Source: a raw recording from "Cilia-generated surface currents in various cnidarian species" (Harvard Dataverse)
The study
The authors filmed live cnidarians of many groups (corals, anemones, corallimorpharians, zoanthids, octocorals, hydrozoans, scyphozoans, cubozoans and a staurozoan) after applying fluorescent beads, to trace any water movement along the body surface. There are usually three specimens or colonies per species, with no recorded treatments or controls.

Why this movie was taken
It is one raw recording of the collection, specimen #3 of the box jellyfish Carybdea marsupialis, probably the small polyp stage rather than the medusa (inferred). A concentrated suspension of 1-5 µm beads was applied at an unrecorded time. Magnified colour video under red fluorescence lighting; beads are bright dots, clumps or clouds, and discs when out of focus. Tissue and background tints depend on the lighting; cilia are not labelled and no tissue stain is recorded. The animal's orientation is unknown, and it may fill part of the view or extend beyond it. The round black border is the edge of the optics. About 0.81 µm/pixel (inferred); 300 frames, 0.0667 s apart, the first 20 s of a 60 s video, one frame in 2 kept. Beads can also move by sinking, leftover flow or the animal's movements, or stick in mucus; whole-view shifts and focus changes can come from the camera or operator.

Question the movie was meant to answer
Do the beads move relative to the animal's surface, and if so where, in what direction and how fast?

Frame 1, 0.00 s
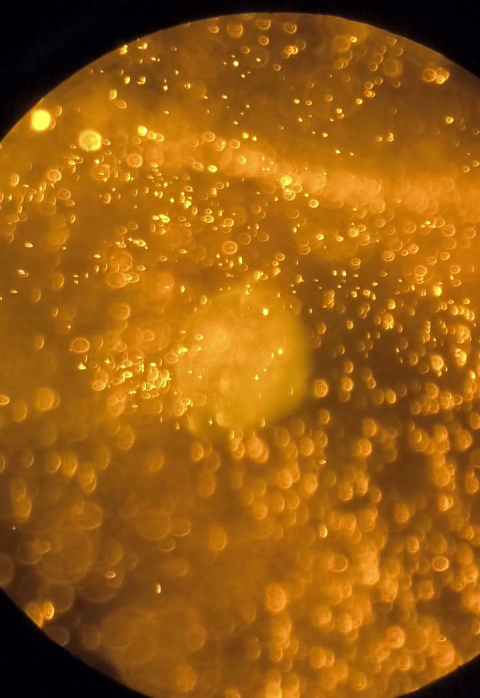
The animal is a *Carybdea marsupialis* specimen, probably a polyp: a small sac with a mouth on a raised hypostome (balloon-shaped in a related box jellyfish, PMC3893091), ringed by tentacles armed with stinging cells. Its wall is two epithelia separated by mesoglea. In many cnidarians, outer epithelial cells carry a single motile cilium, and where these beat in coordination they drag a thin layer of water and mucus along the surface, moving food, clearing debris and renewing the water available for gas exchange. Muscle contraction can also stir the water. The beads test whether this cubozoan drives such a flow: in black corals, particles speed up close to the ciliated surface (PMC13319206), whereas sinking or leftover flow should be slowest against the body.

For now, a rounded, softly outlined swelling roughly 110 µm across is probably part of the animal, perhaps the hypostome or a rounded body end. The diffuse band beyond it shares the tint of the bead clouds rather than that of the swelling, so it is more likely a layer of out-of-focus beads than a tentacle, though this is not certain. A few sharp beads lie over the swelling, either stuck in mucus or suspended just above it, and many more surround it at different depths. One frame cannot show whether the cilia are moving water.

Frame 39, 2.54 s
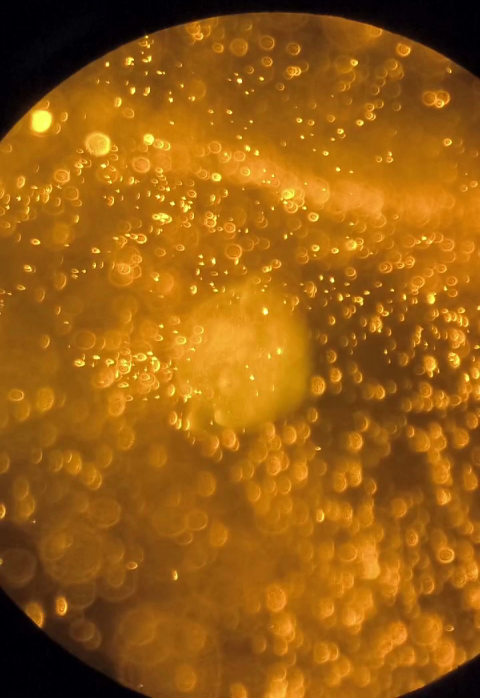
Water already runs along the animal's surface, faster than it arrives, while the body keeps its place. Beads approach from the right at only 3-4 µm/s and from well above at 6-7 µm/s. On reaching the swelling they turn along its contour: one stream passes over the upper flank toward the left at a typical 10-11 µm/s, and another runs under the lower margin and up the left side at about 8-10 µm/s. The fastest beads in both reach about 15-20 µm/s.

The face of the swelling is mixed. Two bright beads hold their places, probably in mucus, which rules out a whole-view shift, while others glide leftward between them at about 6 µm/s. The swelling neither contracts nor shifts, so muscular pumping is an unlikely cause.

Quickening at the surface is what coordinated epithelial cilia would produce; passive flow past a still body should be slowest there. The cilia themselves cannot be seen, and beads at several depths overlap, so this remains an inference. A background drift probably adds to it, because beads far from the animal also move.

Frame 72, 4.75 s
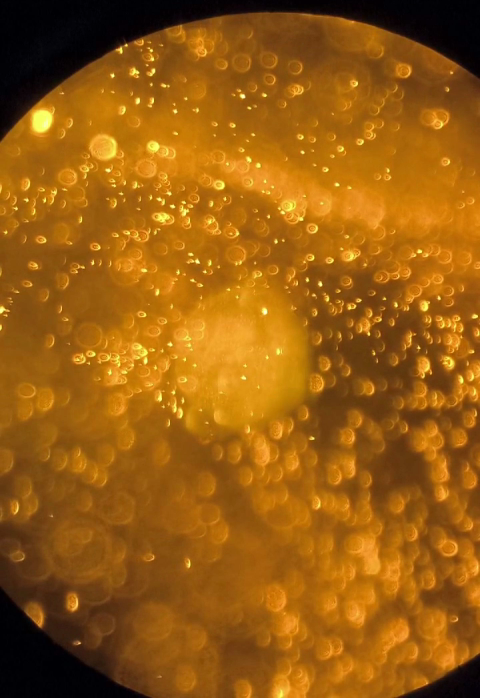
The animal is now bordered by two streams that run round opposite flanks toward the same end. Over the upper flank beads travel at a typical 9-10 µm/s, and along the lower and left margins at about 8-9 µm/s in the opposite rotational sense, so this is not one eddy circling the body. Within 15 µm of the outline beads move at about 9 µm/s, against roughly 4 µm/s at 30-60 µm.

Where the streams meet, at the upper left, beads move away from the body at about 5 µm/s instead of closing on it. Other beads come in from farther left at 3-5 µm/s, so water arriving from both directions there probably turns up or down, a vertical limb this view cannot show.

Over the face, the brightest beads stay fixed while at least three others creep or glide left at about 2-6 µm/s, so retention in mucus is local. The swelling neither contracts nor moves. Surface-driven transport, most likely by cilia, fits better than leftover circulation, but background drift is present too.

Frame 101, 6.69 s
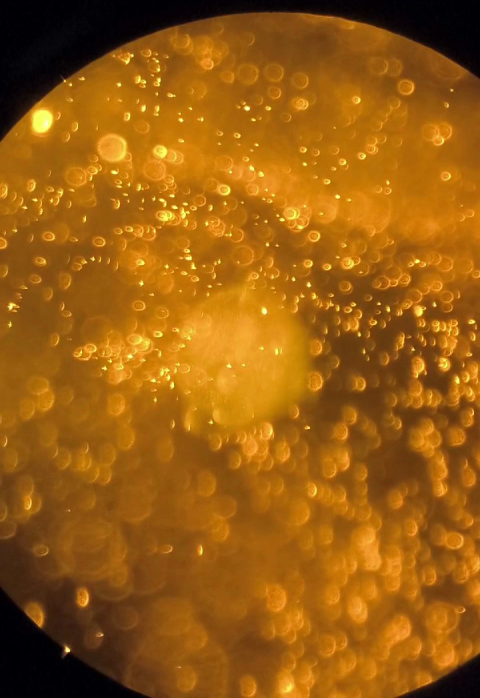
The speed pattern now points to the animal's own surface as a driver. Apart from a small general drift, beads move at about 10 µm/s within 12 µm of the outline, 7-8 µm/s at 12-25 µm, about 5 µm/s at 25-40 µm and only 3-4 µm/s at 40-60 µm. Water sliding passively past a still body does the reverse, because the surface brakes it. In black corals, too, speeds peak next to the ciliated epithelium, although there at hundreds of µm/s (PMC13319206), so this flow is gentle by comparison.

Both streams persist, along the upper flank at a typical 6-9 µm/s and up the left margin at about 9 µm/s, with the fastest beads at 15-20 µm/s. A large out-of-focus clump against the right flank does not move, probably held in mucus, while beads pass beside it at 8-15 µm/s.

Over the face, the bright beads remain fixed, but another bright bead is gliding left at about 6 µm/s. The body does not contract. Cilia remain the likeliest motor, though unseen.

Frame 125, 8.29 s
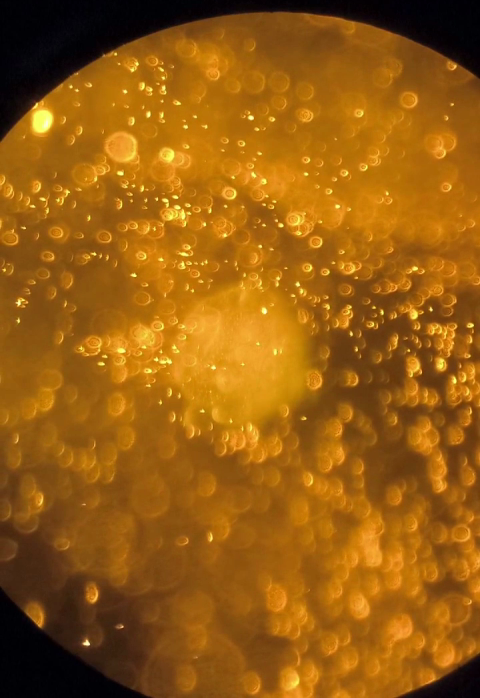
A conspicuous particle joins the transport along the animal's surface at the right margin. An out-of-focus clump slides steadily up this flank at about 16 µm/s, bending inward as the margin curves, and several smaller beads take the same route at 11-18 µm/s. The clump just below stays put, probably caught in mucus. With several particles following one contour, a chance eddy is unlikely and coordinated epithelial cilia become more plausible.

Across the face, the bright bead that had been gliding left at about 6 µm/s stops at roughly 7.5 s, after some 33 µm, and then stays. Something on the surface, probably mucus, has captured it, so carriage and retention occur on the same face.

Elsewhere the pattern holds: beads arrive from the right at 3-4 µm/s, from above at 5-7 µm/s and from far to the lower left at 8-10 µm/s, while those along the left margin reach about 16 µm/s. The lower left beads have quickened and the whole bead field leans slightly rightward, a background drift added to the surface streams. No contraction is visible.

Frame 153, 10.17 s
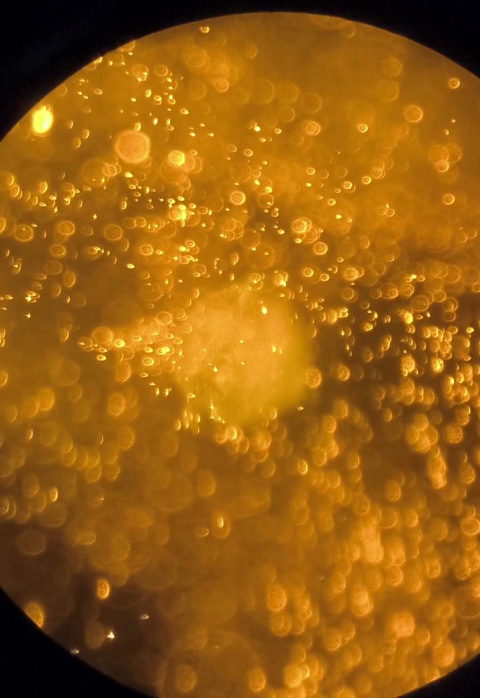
The transport along the animal's right margin carries on over its upper shoulder. The out-of-focus clump covers about 32 µm of this curve at a nearly steady 18 µm/s, then runs into the beads already moving left across the upper flank. Beads arriving from above bend into this same stream, so water is merging here, not stalling. At least two smaller beads climb behind it at about 10 µm/s, so the route is used repeatedly. The fixed clump lower on the flank has not moved.

At the far end, where the upper and left-margin streams meet, a haze of out-of-focus beads is thickening beside the swelling. Beads delivered there probably leave the plane of view and collect, as expected if the converging water turns up or down.

Beads still arrive from the right at about 3 µm/s and from far to the lower left at 8-11 µm/s, while the fastest along the left margin reach about 20 µm/s. Beads caught on the face stay put, others slide, and the body shows no contraction. Beating cilia are plausible but unseen.

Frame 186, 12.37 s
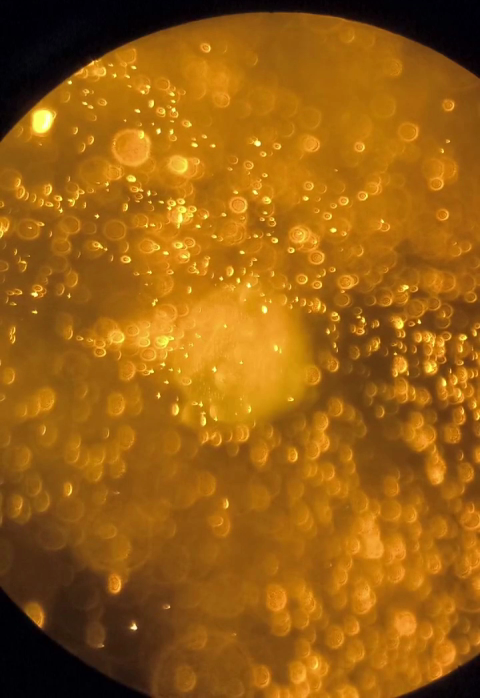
The animal's surface streams continue around a still, uncontracted body, and a free bead now crosses its edge. At the lower right margin, one sharp bead drifts steadily up and inward over the swelling at about 5 µm/s, past beads caught farther in. It kept the same pace while approaching, so it is probably carried over the body at some height by the general inflow.

Surface transport is clearer on the flanks. Another bead climbs the right margin at about 15 µm/s, and the stream over the upper flank now runs at a typical 11-12 µm/s, reaching about 19 µm/s. Beads along the left margin average about 9 µm/s. Incoming water is slower, at 3-5 µm/s from the right and 5-7 µm/s from far above. Near-surface water therefore still outruns its supply, which suits ciliary driving better than a passive circulation.

The bead haze where the streams meet keeps thickening. Distant beads on all sides begin to lean leftward while the stuck ones do not, so a slow sway of the water is superimposed and probably helps the upper stream at present.

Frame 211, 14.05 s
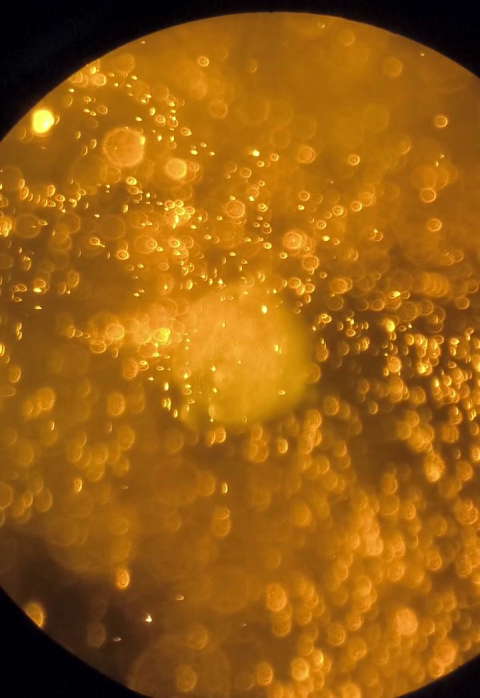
Water keeps streaming along the motionless body, fastest over its upper flank at a typical 13-14 µm/s with some beads above 20 µm/s. Part of this gain is not the animal's: beads on the right now approach at 4-5 µm/s instead of 3-4, and those above lean left, while beads stuck to the swelling do not move. A slow sway of the surrounding water is therefore adding to the surface stream. Along the left margin, beads still climb at about 8-9 µm/s, in the opposite rotational sense, so the sway cannot explain both flanks.

The bead that crossed the lower right edge travels farther inward at about 5 µm/s and is not caught; beads outside that margin approach at much the same speed, so it is probably riding the general inflow above the surface.

The clump long fixed on the right flank begins to creep upward at about 1 µm/s, as if its attachment, probably mucus, were yielding. No contraction is visible. Ciliary driving with a background drift now describes the flow better than drift alone.

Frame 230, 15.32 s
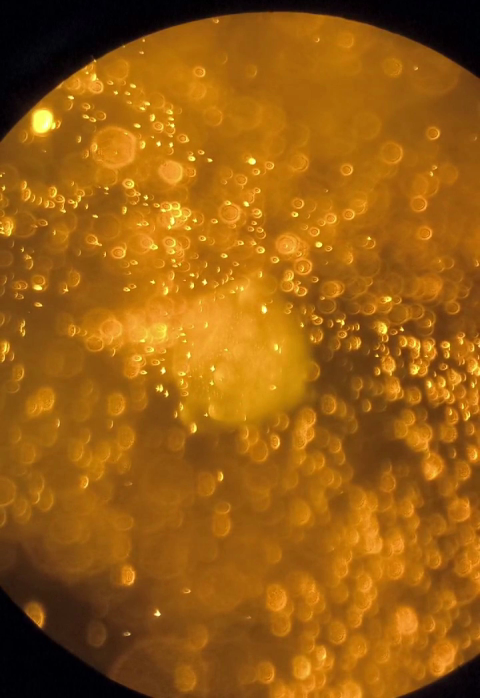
Transport around the animal's edge stays strong while the sway of the surrounding water is near its leftward peak. On the right flank, beads turn from their inward path and climb along the margin at about 10-12 µm/s, feeding a stream over the upper flank that typically moves at about 12 µm/s and reaches 20 µm/s. Along the left margin, others rise at 5-11 µm/s, with the fastest near 17 µm/s.

Because beads to the right are also arriving faster than before, at 5-6 µm/s, some of the upper stream's speed is borrowed. Even with the general drift removed, beads next to the outline move about twice as fast as those 60-100 µm away. Water squeezing passively past a still obstacle would not be fastest against its surface, so this favours cilia. A few beads far above also reach about 10 µm/s, however, so the background is not quiet.

The crossing bead continues at about 6-7 µm/s while the caught beads around it stay fixed. Where the streams meet, the haze of out-of-focus beads is about a quarter brighter than at the start.

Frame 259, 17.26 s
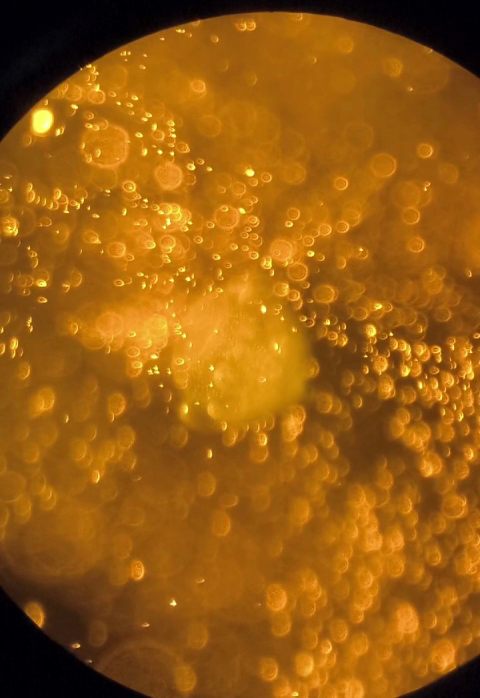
The animal stays uncontracted while the streams along its flanks continue and beads keep reaching its lower edge. One sharp bead below the body closes in obliquely at about 9 µm/s, others move up the lower left margin at about 8-11 µm/s, and the fastest along the left side reach about 16 µm/s. On the right flank, beads still turn into the upper stream, followed at 11-12 µm/s as they pass the shoulder, so transport there is continuous and not a single episode.

Fewer sharp beads now mark the upper flank, and many there are out-of-focus discs moving more slowly, so the stream is harder to read as its beads spread to other depths. The leftward sway of the surrounding water is also easing, which removes part of the earlier help.

Incoming water is slower: 4-5 µm/s from the right and up to about 9 µm/s from far above. Over the face, the crossing bead moves inward at about 5 µm/s past beads still caught, probably in mucus. Ciliary driving remains the best-supported explanation, but it is not directly seen.

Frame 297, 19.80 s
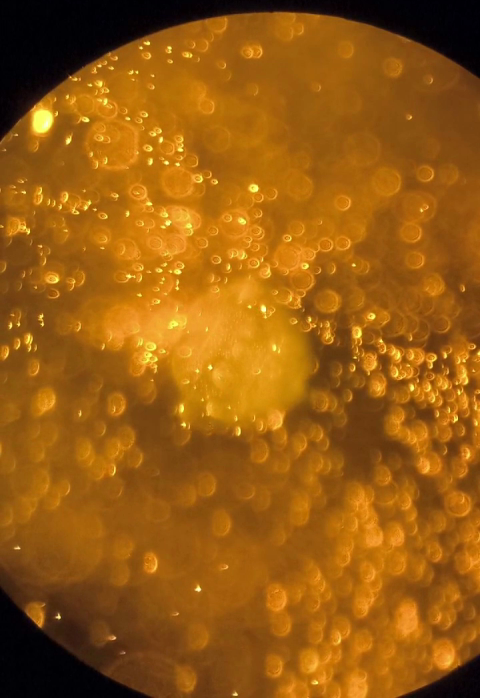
Water runs along the animal's lower edge as well as toward it. The sharp bead that was closing in from below turns along the margin and reaches the lower left corner at about 14 µm/s, while others slide beneath the body and round the same corner at 7-13 µm/s. They follow one contour, as beads carried by coordinated cilia on the outer epithelium would.

The flow divides around the body: this lower stream climbs the left side, and beads from the right flank pass over the upper side, where one is still followed at 14 µm/s. Most upper-flank beads are now slower, typically 3-6 µm/s, as the sway of the surrounding water returns rightward against them. The same reversal speeds the beads far to the lower left to 9-11 µm/s, so their pace says more about background drift than about the animal.

Elsewhere beads approach from the right at 2-4 µm/s. The crossing bead slows to about 3 µm/s, others stay caught, and the clump on the right flank has crept only about 8 µm since 12.37 s. No contraction occurs. Movement relative to the animal is clear and surface-driven flow is well supported, although the cilia are unseen.

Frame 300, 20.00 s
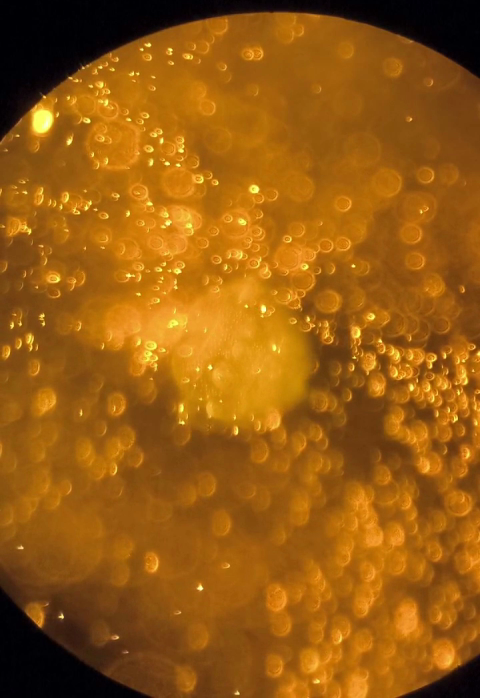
The animal shows no new response over this 0.2 s: its body stays uncontracted and the water keeps moving as before. The sharp beads far to the lower left advance by roughly 2 µm, in keeping with their 9-11 µm/s, while those beyond the upper right shoulder shift inward by only 1-2 µm. The bright beads on the swelling hold their places, probably in mucus.

This is too brief to show any change in the streams along the flanks. Over the whole 20 s, water moves relative to the animal without visible muscular pumping, in two streams that hug opposite flanks, run fastest against the surface and meet at the upper left. Coordinated epithelial cilia explain that pattern better than leftover or convective circulation, which should be slowest at the body. A slow sway of the surrounding water is superimposed, and without a dead or cilia-arrested animal the ciliary motor remains an inference.

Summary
This *Carybdea marsupialis* specimen, probably a polyp, shows a rounded swelling about 110 µm across that does not visibly contract, with water moving along its surface throughout. Beads approach from the right at about 3-5 µm/s and from above at about 6-7 µm/s, then quicken at the margin. One stream runs over the upper flank toward the left and another under the lower margin and up the left side, typically at 8-12 µm/s with the fastest beads near 20 µm/s; between 7 and 10 s one clump climbs the right flank at 16-18 µm/s. The streams meet at the upper left, where beads leave the body and a haze of out-of-focus beads thickens until about 17 s. The upper stream is weaker from about 16 s, when its beads spread to other depths.

Over the face, some beads stay fixed while others glide; one glides about 33 µm and then stops at 7.5 s. A slow sway of the surrounding water, leaning rightward near 9 s, leftward near 15 s and rightward again by 19 s, is superimposed. In black corals, too, speeds peak beside the ciliated surface (PMC13319206), so epithelial cilia are the likely motor here, although they are not seen.

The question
Yes, beads move relative to the animal's surface: they travel while others stuck to the swelling stay put. They move from the right and below, round both flanks in opposite rotational senses, toward the upper left. With the general drift removed, speed falls from about 7-11 µm/s within 12 µm of the outline to 3-4 µm/s at 60-100 µm. Passive flow past a still body should be slowest at its surface, so this supports driving by the animal. In the two other specimens as well, the fastest tracked beads ran along the body. Limits remain: scale and depth are approximate, overlapping beads make some tracks uncertain, some distant beads reach 9-12 µm/s, and no dead or cilia-arrested animal was available to compare.

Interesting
1. Water probably leaves vertically where the streams meet. The haze there brightens by about a quarter while a nearby area dims slightly, and a large bead to the upper left spreads from about 15 to 39 µm across while a bead on the swelling stays sharp, so refocusing is unlikely. Confidence is moderate for depth change, low for its direction or cause, since sinking also fits. Three-dimensional tracking would test it.

2. The surface both carries and captures beads. Gliding followed by arrest, beside beads that never move, suggests patches of sticky mucus under a moving layer, which could hold food. Confidence is high for capture, low for mucus. Mucus staining and high-speed imaging of cilia would help.

3. The diffuse band present at the start was probably a layer of out-of-focus beads, not a tentacle. It has the tint of the bead clouds, drifts toward the swelling at a few µm/s and fades from about 8 s as the region around it fills in. Confidence is moderate; a focal stack would settle it. To separate ciliary driving from background sway, cilia could be arrested reversibly with sodium orthovanadate, as in a coral study (PMC7200650): the fast layer at the surface should vanish and the sway remain.

